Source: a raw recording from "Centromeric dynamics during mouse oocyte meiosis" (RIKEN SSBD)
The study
A collection of confocal time-lapses of mouse oocytes in meiosis, on SUMO, PIAS ligases, Sgo2 and PP2A at centromeres, and on centromeric cohesion.

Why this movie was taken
It is one recording of several. This oocyte expresses mNeonGreen-CENP-C (green; CENP-C is a centromere protein) and H2B-mCherry (magenta, chromosomes). Other oocytes in the set express PIAS1(dn), a dominant-negative C350S SUMO ligase, or PIAS1 or PIAS1(dn) fused to CENP-C; CENP-C alone is probably their comparison, but the record does not say so. Single fluorescence panel, no transmitted light: maximum projection of 10 planes 2.7 µm apart, so depth is lost and objects at different heights can overlap. 0.068 µm per pixel, field 30 µm. 38 frames about 20.1 min apart, 0 to 742.1 min; 19 are missing and black, so events may fall in gaps. The stage at the first frame is not recorded and no treatment time is given. Whole-field jumps are probably microscope re-centring. Smoothed, gamma 0.8, one fixed contrast per channel for this movie; bleaching is uncorrected, so brightness changes need caution.

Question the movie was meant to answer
Not stated; probably, how do the chromosomes and the CENP-C signal behave over time in an oocyte expressing this fusion?

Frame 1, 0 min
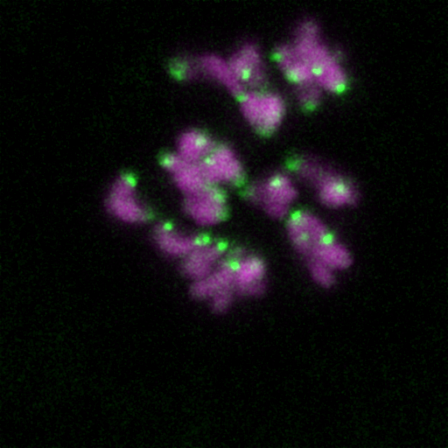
This mouse oocyte appears to be early in meiosis I, with condensed chromosomes not yet gathered on a spindle equator. A mouse oocyte enters this division with 20 bivalents, each a pair of homologues joined by crossovers and by cohesin along their arms. Mouse centromeres lie almost at the chromosome ends, and CENP-C there links centromeric chromatin to the outer kinetochore, which binds microtubules. Normally the two homologues attach to opposite poles and the bivalents align. Separase then cuts arm cohesin, while Sgo2–PP2A protects centromeric cohesin so that sisters stay paired until meiosis II.

Here H2B marks stubby, partly overlapping chromosome bodies scattered over roughly 20 µm, and mNeonGreen-CENP-C sits in compact foci, many at their tips, as expected for such centromeres. The fusion therefore reaches centromeres. Neither marker shows a diffuse, nucleus-shaped haze, so the nuclear envelope has probably already broken down, making prometaphase I the likeliest stage, although spindle and envelope are unlabelled. Overlap in the projection prevents a reliable count of bivalents or kinetochores.

The recording can test whether an oocyte carrying this fusion aligns and separates its chromosomes, and whether CENP-C stays at centromeres, probably as the baseline for tethering PIAS1 there.

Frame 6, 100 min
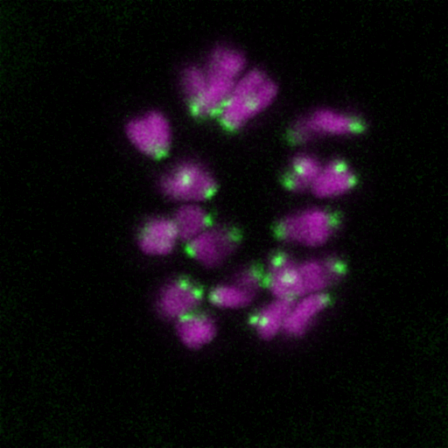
The oocyte is still in prometaphase I, and its bivalents have rearranged from scattered clumps into a loose ring around a chromosome-poor centre, with more of them now distinguishable as short, smooth bodies. In the group at one end of the ring, CENP-C foci face the hollow while the arms point outward. Elsewhere several bivalents carry foci at opposite ends, as expected if the two homologues' centromeres are being pulled apart while arm cohesion and crossovers still hold them together.

In other mouse oocyte studies, the growing microtubule mass pushes arms outward while kinetochores engage it, forming a "prometaphase belt" before alignment. That is probably happening here, with unlabelled microtubules filling the hollow. Opposed foci do not prove correct attachment to both poles, because the spindle axis is unknown and the projection hides depth.

There is no equatorial plate and no sign of anaphase. The CENP-C fusion has become more centromere-restricted: its weak coat along the arms has fallen by more than half since 0 min, while the foci are as strong as before and H2B is unchanged. Loosely held fusion has probably left the arms while the centromeric pool stayed bound.

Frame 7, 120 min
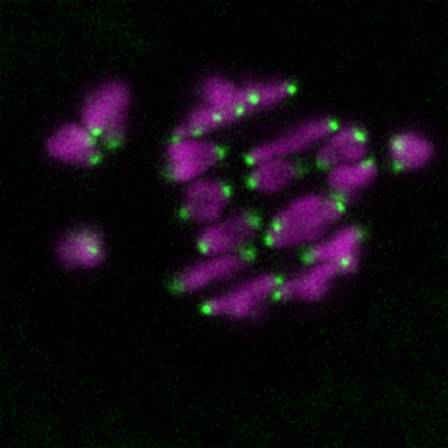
The oocyte's bivalents have gone from a loose ring to a mostly bipolar arrangement within about 20 min. Most now lie roughly parallel, with CENP-C foci at opposite ends, and several look drawn out into rods. A shared axis like this suggests that a bipolar spindle has formed and that homologous kinetochores are being pulled toward opposite poles, while crossovers and arm cohesin resist. Rotation of bivalents, or of the whole spindle, into the viewing plane could account for some of the apparent lengthening.

Alignment is incomplete: the oriented bivalents are staggered along the axis rather than gathered into one plate. A few chromosome bodies also lie outside the group, beyond both its ends. Three of these turn their CENP-C foci toward the group and their arms away, so they are probably bivalents at or behind a pole, with both homologues attached to the same side or not yet stably attached.

Opposed centromeres remain joined by chromatin in many bivalents, so this is late prometaphase I, not anaphase.

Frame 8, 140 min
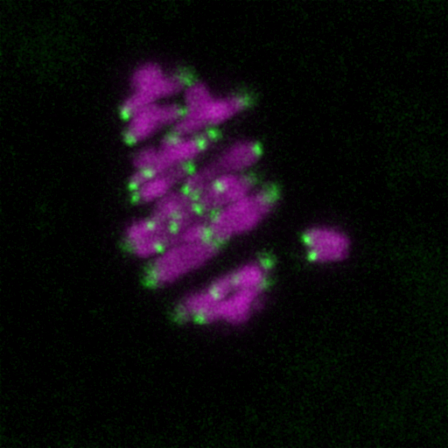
The oocyte is congressing its bivalents toward the spindle equator. The group has narrowed along its pole-to-pole axis and become longer across it, so an equatorial band is taking shape. The three chromosome bodies that lay beyond one end of the group are no longer seen there and have probably joined it, which suggests that misplaced bivalents can still be captured and moved. In mouse oocytes such bivalents usually slide along microtubules by kinetochore motors, then correct their attachments.

One bivalent remains outside, probably the straggler already at that end. Its two CENP-C foci sit side by side facing the group, with its arms trailing outward, so its homologous centromeres are not opposed and it is still not bi-oriented.

Alignment is incomplete. Many CENP-C foci still lie inside the band, probably because bivalents are staggered along the axis, although overlap in depth adds to this. No two chromosome sets have parted, so this remains late prometaphase I.

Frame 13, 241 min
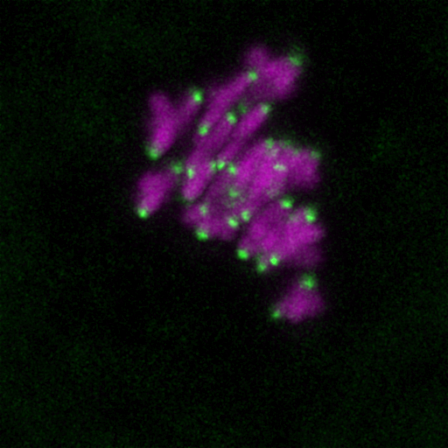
The oocyte is still holding its bivalents under tension in meiosis I, about 100 min on, and no chromosome remains stranded far outside the group. The former straggler has probably been captured and brought in, although the missing frames prevent tracing it. A separate body at one end of the band now has its two CENP-C foci spread along roughly the common axis; it may be that bivalent, now bi-oriented, or a different one.

Several bivalents near the other end are thin rods with CENP-C near their ends, consistent with kinetochores pulling homologues poleward against crossovers and arm cohesin. Their stagger along the axis shows that alignment is still loose, so this is late prometaphase or an imperfect metaphase I. In mouse oocytes, stable kinetochore–microtubule attachments typically take hours to mature, which probably explains the wait.

No two chromosome sets have separated, so there is no sign of anaphase, and CENP-C remains in discrete centromeric foci.

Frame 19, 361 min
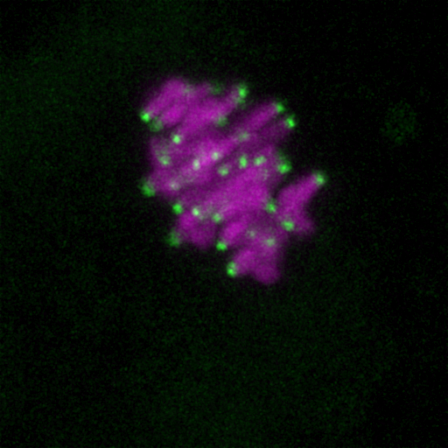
The oocyte has gathered its bivalents into a more compact, ordered array, so it is moving from late prometaphase toward metaphase I. The separate body at one end still stood apart at 261 min but lay against the band by 281 min. The gaps between the rods near the other end also closed by about 301 min, after which the overall arrangement changed little. Most bivalents now run roughly parallel, and many CENP-C foci line the two pole-facing edges, as expected when homologous kinetochores pull in opposite directions while crossovers and arm cohesin hold.

Alignment is still imperfect. One bivalent has sat displaced toward one pole since about 301 min, although its CENP-C foci point to opposite poles. It is therefore probably bi-oriented but off-centre. Foci inside the band reflect such stagger, plus overlap in depth.

The homologues have not separated. Probably separase remains inhibited while attachments mature and APC/C activity builds, but neither is reported here.

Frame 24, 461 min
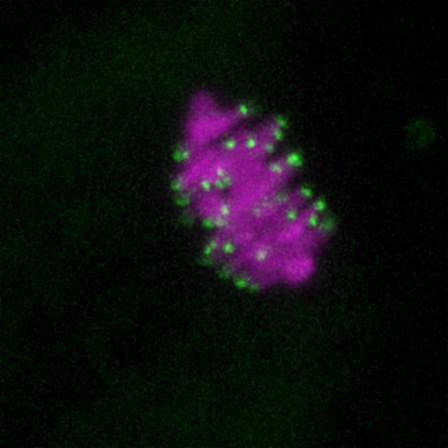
The oocyte has brought its bivalents into a tighter array that now fits metaphase I, though alignment is still imperfect. The CENP-C foci have settled into two more even rows along the pole-facing edges, and their overall pole-to-pole spread has shrunk from roughly 10 to 8 µm, leaving chromatin between them. No bivalent now stands off toward one pole. The one that did has probably been pulled back to the equator, although it cannot be traced with certainty, and spindle tilt could account for some of the narrowing.

This is how opposing kinetochore pulls should balance on bi-oriented bivalents. At both ends of the plate, chromosome arms project outward, away from the CENP-C foci, as expected for arms splayed at the spindle's rim. The foci still inside the band suggest residual stagger or overlap in depth.

Chromatin still bridges the two rows, so the homologues have not separated. Arm cohesion is therefore probably still intact, and CENP-C remains at centromeres.

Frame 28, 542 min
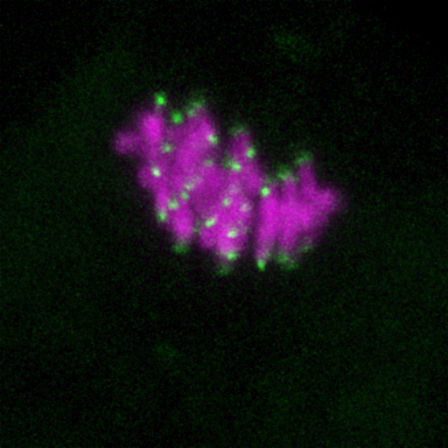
The oocyte is still in meiosis I, holding its bivalents stretched between opposing pulls, while the whole array has turned by roughly 40° since 481 min. The bivalents and the plate turned together, so the unlabelled spindle, or the entire oocyte, probably rotated. Spindles in mouse oocytes commonly reposition toward the cortex late in meiosis I, but no cortex is labelled here to test that.

The bivalents at one end of the plate now run side by side as rods, with CENP-C at both tips and unbroken chromatin between, the clearest sign yet of bi-orientation. The other end is broader and staggered, with foci spread over about 10 µm along the axis, and the plate looks bent. The tightening I described at 461 min therefore did not last, and was probably partly spindle tilt or a passing fluctuation.

No homologues have separated, so widespread removal of arm cohesin is unlikely to have begun. CENP-C remains centromeric; its blurrier foci may simply be out of focus.

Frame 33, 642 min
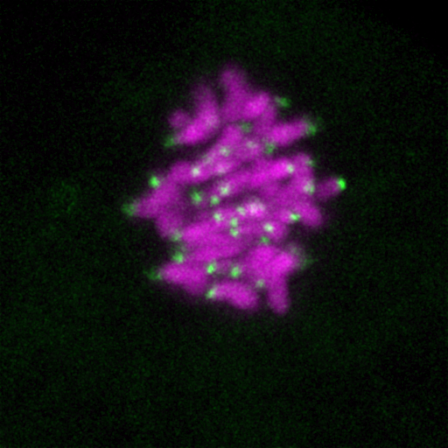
The oocyte briefly restored a metaphase I plate, then its array turned and loosened along the spindle axis, with the step between hidden by missing frames. By 562 min CENP-C foci again edged both pole-facing sides, about 9–10 µm apart at most. The looseness I stressed at 542 min was therefore transient, or partly a matter of viewing angle. Two faint fusion-bearing bodies lay opposite each other about 11 µm from the plate's centre, probably near the spindle ends, as in a sibling oocyte whose spindle shows in transmitted light.

By 642 min the chromosomes' shared axis has turned by about 90°. One such body has turned with it and still lies about 11 µm out, so the spindle probably rotated within the plane of view and tilt is a poor explanation for what follows. The foci now span about 14 µm along the axis, the chromosomes cover about a third more area, and chromatin-poor gaps separate neighbouring rods. Near both ends of the plate, some shorter bodies have CENP-C facing outward and arms trailing inward. They could be staggered bivalents, homologues drawn unusually far apart, or pairs already parted; earliest anaphase I is also possible. In aged mouse oocytes, bivalents stretched beyond 12 µm often go on to fall apart into univalents (PMC4507009).

Long rods still cross the middle and no clear gap divides two chromosome sets, so separase activation cannot be inferred. CENP-C remains centromeric.

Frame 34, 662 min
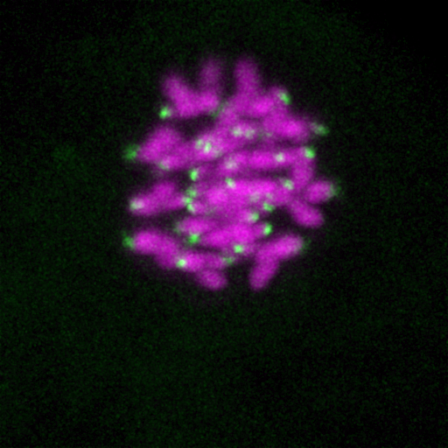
The oocyte is still holding bivalents under tension, and the early-anaphase possibility I raised at 642 min has weakened. Twenty minutes on, the CENP-C foci still span about 14 µm along the shared axis, and no gap has opened between two chromosome sets. Once separase acts in mouse oocytes, homologues usually part decisively within such an interval.

The bivalents have become more parallel. In the middle, several short rods now carry CENP-C near both ends, the foci roughly 5 µm apart, as expected for bi-oriented homologues still joined by crossovers and arm cohesin.

Other chromosome bodies flank this core on both sides, CENP-C outward and arms inward. They may be poleward-displaced bivalents, stretched bivalents whose links are hidden by overlap, or a few homologues that parted early; the projection cannot tell. At the rim, chromosome arms splay away from the core. CENP-C stays in discrete centromeric foci.

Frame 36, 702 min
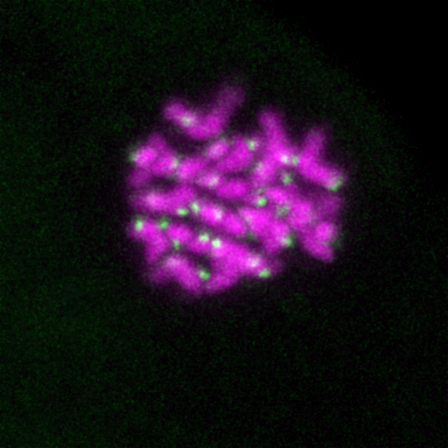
The oocyte has still not separated its homologues into two sets, but its array has become less ordered. About an hour after I raised early anaphase, the CENP-C foci still span roughly 14 µm with chromatin throughout, so a normal, synchronous anaphase I at 642 min is now very unlikely.

The common axis has turned by about 20°, and the two rows of foci that edged the central rods have dispersed through the interior. More of the chromatin appears as short, separate bodies, although a few rods still carry CENP-C toward both ends. A V-shaped chromosome stands apart at the rim.

Spindle tilt could foreshorten bivalents and scatter their centromeres in projection. Alternatively, bivalents may be drifting from the equator, or some homologues may have lost their links without moving poleward together. The missing intermediate frame and overlap prevent a choice. Unstable attachments could be prolonging checkpoint inhibition of separase, but neither is measured. CENP-C remains in discrete foci, some fainter, possibly through bleaching or depth.

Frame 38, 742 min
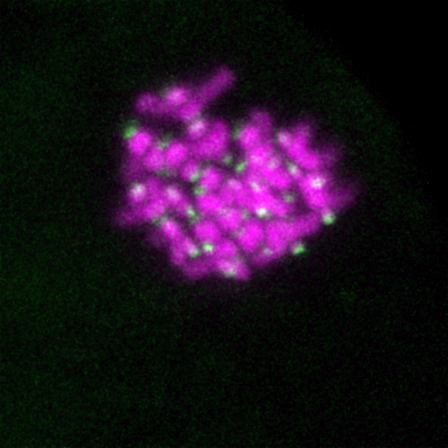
The oocyte ends the recording without a visible anaphase I: its chromosomes stay in one cluster about as broad as at 702 min. They rearranged by 722 min, and at 742 min many appear as short, rounded bodies with CENP-C foci scattered among them. The foci still spread over about 14 µm and no longer share a clear axis. Loss of biorientation, or bivalents that have come apart into univalents, would look like this. A spindle turned toward an end-on view could also produce it, since no spindle end can be placed with confidence now. Separation along the viewing axis could likewise be hidden, though no compact anaphase sets are recognisable.

The V-shaped chromosome remains at the rim, with its CENP-C on one arm rather than at the apex, and has not moved decisively poleward.

Faint cytoplasmic fusion signal ends along a curve about 4–5 µm away, probably the oocyte surface; this refines my 542 min remark by suggesting that the chromosomes lie near the cortex.

Other mouse oocytes have reached metaphase II by 12–14 h after envelope breakdown (PMC4507009), and two siblings with this same fusion parted their homologues 6–7 h into filming, so over 12 h here means delay or arrest. A third sibling also kept a metaphase I plate past 14 h of filming. Checkpoint signalling, the fusion or light damage could contribute. CENP-C nevertheless remains in discrete foci, so centromere binding persists.

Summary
Meiosis I must bi-orient 20 bivalents and then part homologues while keeping sister centromeres together. Kinetochores, built on CENP-C, pull homologues poleward against crossovers and arm cohesin.

This oocyte began with scattered condensed bivalents, probably in prometaphase I. They formed a loose ring by 100 min, as the fusion's weak coat along the arms faded, and shared a common axis by 120 min, which implies a bipolar spindle. By 140 min a band had formed, with one straggler outside; none lay far outside by 241 min. The array tightened by 361 min and resembled metaphase I at 461 min, with CENP-C foci along both pole-facing edges.

Alignment then fluctuated. The array turned and loosened by 542 min and was a plate again by 562 min. By 642 min it had turned about 90°, the foci spanned about 14 µm and the chromosomes covered about a third more area. Faint bodies probably marking the spindle ends kept their distance through this turn, so the loosening is probably real rather than a tilted view. Order declined further from 702 min, and at 742 min many short bodies lay in one cluster. Two homologue sets never visibly parted. Spindle, cohesin and separase were not labelled.

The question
The movie answers it partly. It shows clearly that the fusion labels discrete centromeric foci from 0 to 742 min, and that bivalents in its presence can orient and congress (120–140 min) and form a metaphase-like plate (461 min). No anaphase I is visible, although missing frames and projection limit certainty after 642 min; separation along the viewing axis at 742 min cannot be excluded.

Foci look weaker against chromatin at 742 min, but bleaching, focus and accumulating H2B-mCherry could explain this. Among three sibling recordings with the same fusion, two parted their homologues 6–7 h into filming and one held a metaphase I plate past 14 h. The fusion therefore does not always block division, and delay is not unique to this oocyte. Without an oocyte lacking the fusion, its contribution to the delay, or that of light, cannot be judged.

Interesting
1. The straggler at 140 min held both CENP-C foci side by side facing the band, and no distant straggler remained by 241 min. Late capture and correction of a misattached bivalent is likely, though it was not tracked. Faster 3D imaging with labelled microtubules, with and without Aurora B/C inhibition, would test this.

2. Order achieved at 461 min and regained at 562 min was lost by 642–742 min. Some bivalents may have staggered or overstretched, or come apart into univalents, during a prolonged arrest; in aged mouse oocytes overstretching precedes such separation (PMC4507009). The loosening along the axis is moderately secure, the separation of homologues much less so, because overlap hides the links. Full z-stacks with kinetochore tracking and a spindle marker, then chromosome spreads stained for Rec8, would separate these.

3. The faint cytoplasmic edge, probably the oocyte surface, lay roughly 8 µm from the chromosomes at 642 min and 4–5 µm at 742 min. The spindle may have approached the cortex without anaphase, suggesting that positioning can proceed while separation waits; the arrested sibling's spindle also lay beside the surface. Confidence is moderate, since projection distorts distance. Labelling membrane and spindle, with actin or formin-2 inhibition, would test it.

